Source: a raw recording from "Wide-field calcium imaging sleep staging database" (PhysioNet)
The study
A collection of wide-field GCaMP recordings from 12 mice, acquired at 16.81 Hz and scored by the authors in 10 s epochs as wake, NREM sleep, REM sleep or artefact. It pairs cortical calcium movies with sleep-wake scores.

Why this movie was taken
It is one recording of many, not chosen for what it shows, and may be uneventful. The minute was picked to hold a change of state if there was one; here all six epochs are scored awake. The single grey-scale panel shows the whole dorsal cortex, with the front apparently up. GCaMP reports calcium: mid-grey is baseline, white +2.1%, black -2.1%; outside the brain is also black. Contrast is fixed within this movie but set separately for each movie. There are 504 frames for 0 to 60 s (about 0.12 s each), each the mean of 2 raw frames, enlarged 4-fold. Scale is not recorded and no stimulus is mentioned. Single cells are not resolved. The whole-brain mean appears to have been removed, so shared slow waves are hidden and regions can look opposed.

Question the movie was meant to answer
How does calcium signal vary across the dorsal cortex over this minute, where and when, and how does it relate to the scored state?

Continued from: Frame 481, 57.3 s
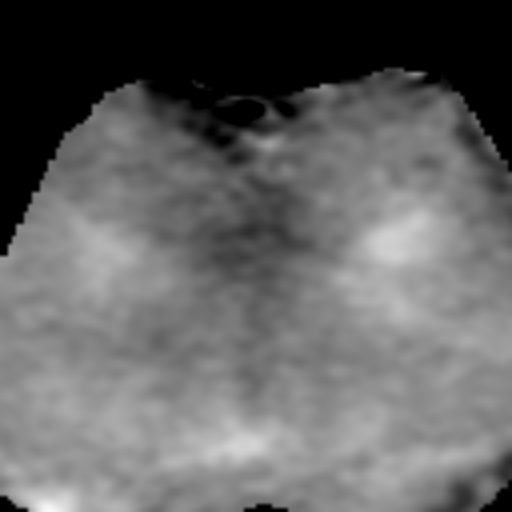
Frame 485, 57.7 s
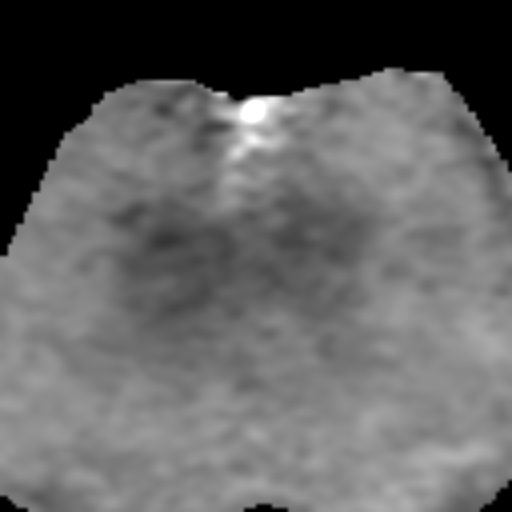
Sensorimotor activity ends and the same part of the cortex swings into its dip. The left lateral patch fades first and is gone by 57.5 s, while the right stays strong at 57.4 s and is nearly lost by 57.6 s. The right also faded last after the second surge, but in the first episode the left stayed active longer, so the order may depend on the movement made rather than on a fixed difference between hemispheres. So fast a fall is near the limit of GCaMP decay, so incoming blood or motion may be hastening it.

The medial low spreads sideways and slightly backward, becoming two broad areas by 57.7 s in probable motor and limb cortex, as after the second surge. They reach where the paired rise stood at 56.5 s, which strengthens the suspicion that the growing low exaggerated the outward shift of activity. Blood drawn in by neurovascular coupling or reduced firing could cause it.

The sagittal sinus becomes a low line at 57.4 s and loses it by 57.5 s, while its front keeps reversing until 57.7 s. Such reversals fit brain displacement better than spiking, although the confluence has settled.

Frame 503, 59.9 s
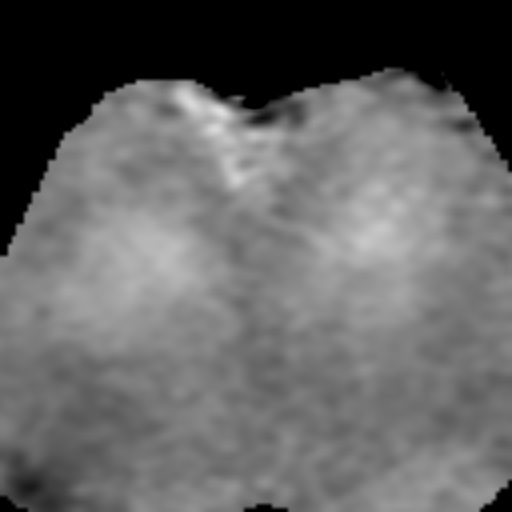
Sensorimotor cortex recovers from its dip, and a new rise appears abruptly in both hemispheres. The paired low areas are still strong at 58.1 s, weaken by 58.4 s, linger longer on the right and are nearly gone by 59.2 s, a gradual recovery that suits blood washing out or firing returning. Right frontal cortex, probably secondary motor, rises from about 59.0 s, and the activity broadens backward and sideways by 59.5 s, but it almost vanishes at 59.8 s. One frame later, at 59.9 s, smooth patches stand about 0.6–0.7% above the mean on both sides, probably in forelimb sensorimotor cortex. Motor planning leading into movement and returning sensation could produce this order, but the gap between the two rises means they may be separate events, and no movement was seen.

The sagittal sinus stays near baseline behind its unstable front, favouring a neuronal rise. However, the right frontal edge drops out and the left posterior corner stays low, so slight brain displacement probably contributes. The minute ends with recurrent regional activity and vascular or motion effects, compatible with scored wakefulness but not proof of it.

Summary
In the dorsal cortex of this mouse, firing lets calcium into neurons and GCaMP brightens, while blood volume and brain position also alter the light. Activity was regional and brief, usually paired across hemispheres. Limb sensorimotor cortex rose at about 4.5, 9.9, 22.4, 31.3, 39.6, 48.5, 53.8 and 56.7 s, by roughly 0.4–0.9%. After five of these (4.5, 9.9, 22.4, 31.3 and 56.7 s) it fell about 0.6–1.1% below the mean one to three seconds later; the dip after 39.6 s was weak and none followed 48.5 or 53.8 s. Around three rises (4.8, 22.2 and 56.2 s) the sagittal sinus and posterior confluence surged within fractions of a second, which suits brain displacement or altered venous filling during a body movement. Frontolateral cortex rose on both sides at 18.5, 37.1 and 52.5 s, and limb cortex also dipped at 27.9 and 43.2 s without a clear rise just before. Medial cortex rose at 38.9 s. A forelimb sensorimotor rise was under way at 59.9 s. Movement, whisking and facial activity were inferred, never seen.

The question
The movie answers partly. It shows where and when the signal varies: most repeatedly in bilateral limb sensorimotor cortex (rises at 9.9, 22.4, 39.6 and 56.7 s, dips at 7.9, 11, 24.3, 32.7 and 58.1 s), and less often in lateral, frontolateral and medial cortex (27.9, 37.1 and 38.9 s). The strongest changes follow veins (4.8, 7.2, 22.2 and 56.2 s) and are probably not spiking. The relation to state is not answered: all six epochs are scored awake, so there is no sleep to compare. In another minute of this mouse, limb cortex fluctuated about as much in epochs scored NREM as in those scored awake, so such swings do not by themselves identify waking, and removing the whole-brain mean hides the shared slow waves that would help to mark NREM sleep.

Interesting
1. Sensorimotor rises turned into dips mainly when the brain margins also shifted. All five clear dips after a rise came with a dark posterior streak or a jump at the left posterior corner, two of them without a sinus surge (9.9 and 31.3 s), whereas rises of similar size at 39.6, 48.5 and 53.8 s lacked these signs and a strong dip. Real movements may draw in blood, whose haemoglobin absorbs light, or recruit inhibition; displacement itself could contribute. This laboratory's published method corrects GCaMP with green reflectance (PMC5648115), and if that was done here only a residue of blood should remain. The sequence is fairly certain, its cause is not. Reflectance images, a calcium-insensitive fluorophore and electrode recordings would separate them.

2. The sinus and confluence surged together three times. Abdominal or other body contraction may displace the brain or squeeze venous blood. A non-neuronal origin is fairly certain, the movement is a guess. The order of sensorimotor rise and surge varied: the sinus brightened first near 4.3 s, both began together near 22.1 s, and the rise led by about a quarter of a second near 55.9 s. Body video, abdominal electromyography and tracking of vessel position could test it.

3. Which hemisphere faded last changed between episodes: the left stayed active longer near 5 s, the right near 23, 32 and 57 s. This could reflect which limbs moved, or uneven illumination, expression or brain tilt. Confidence is low from one minute. Comparing more minutes and mice with limb tracking, and checking orientation, would test it.

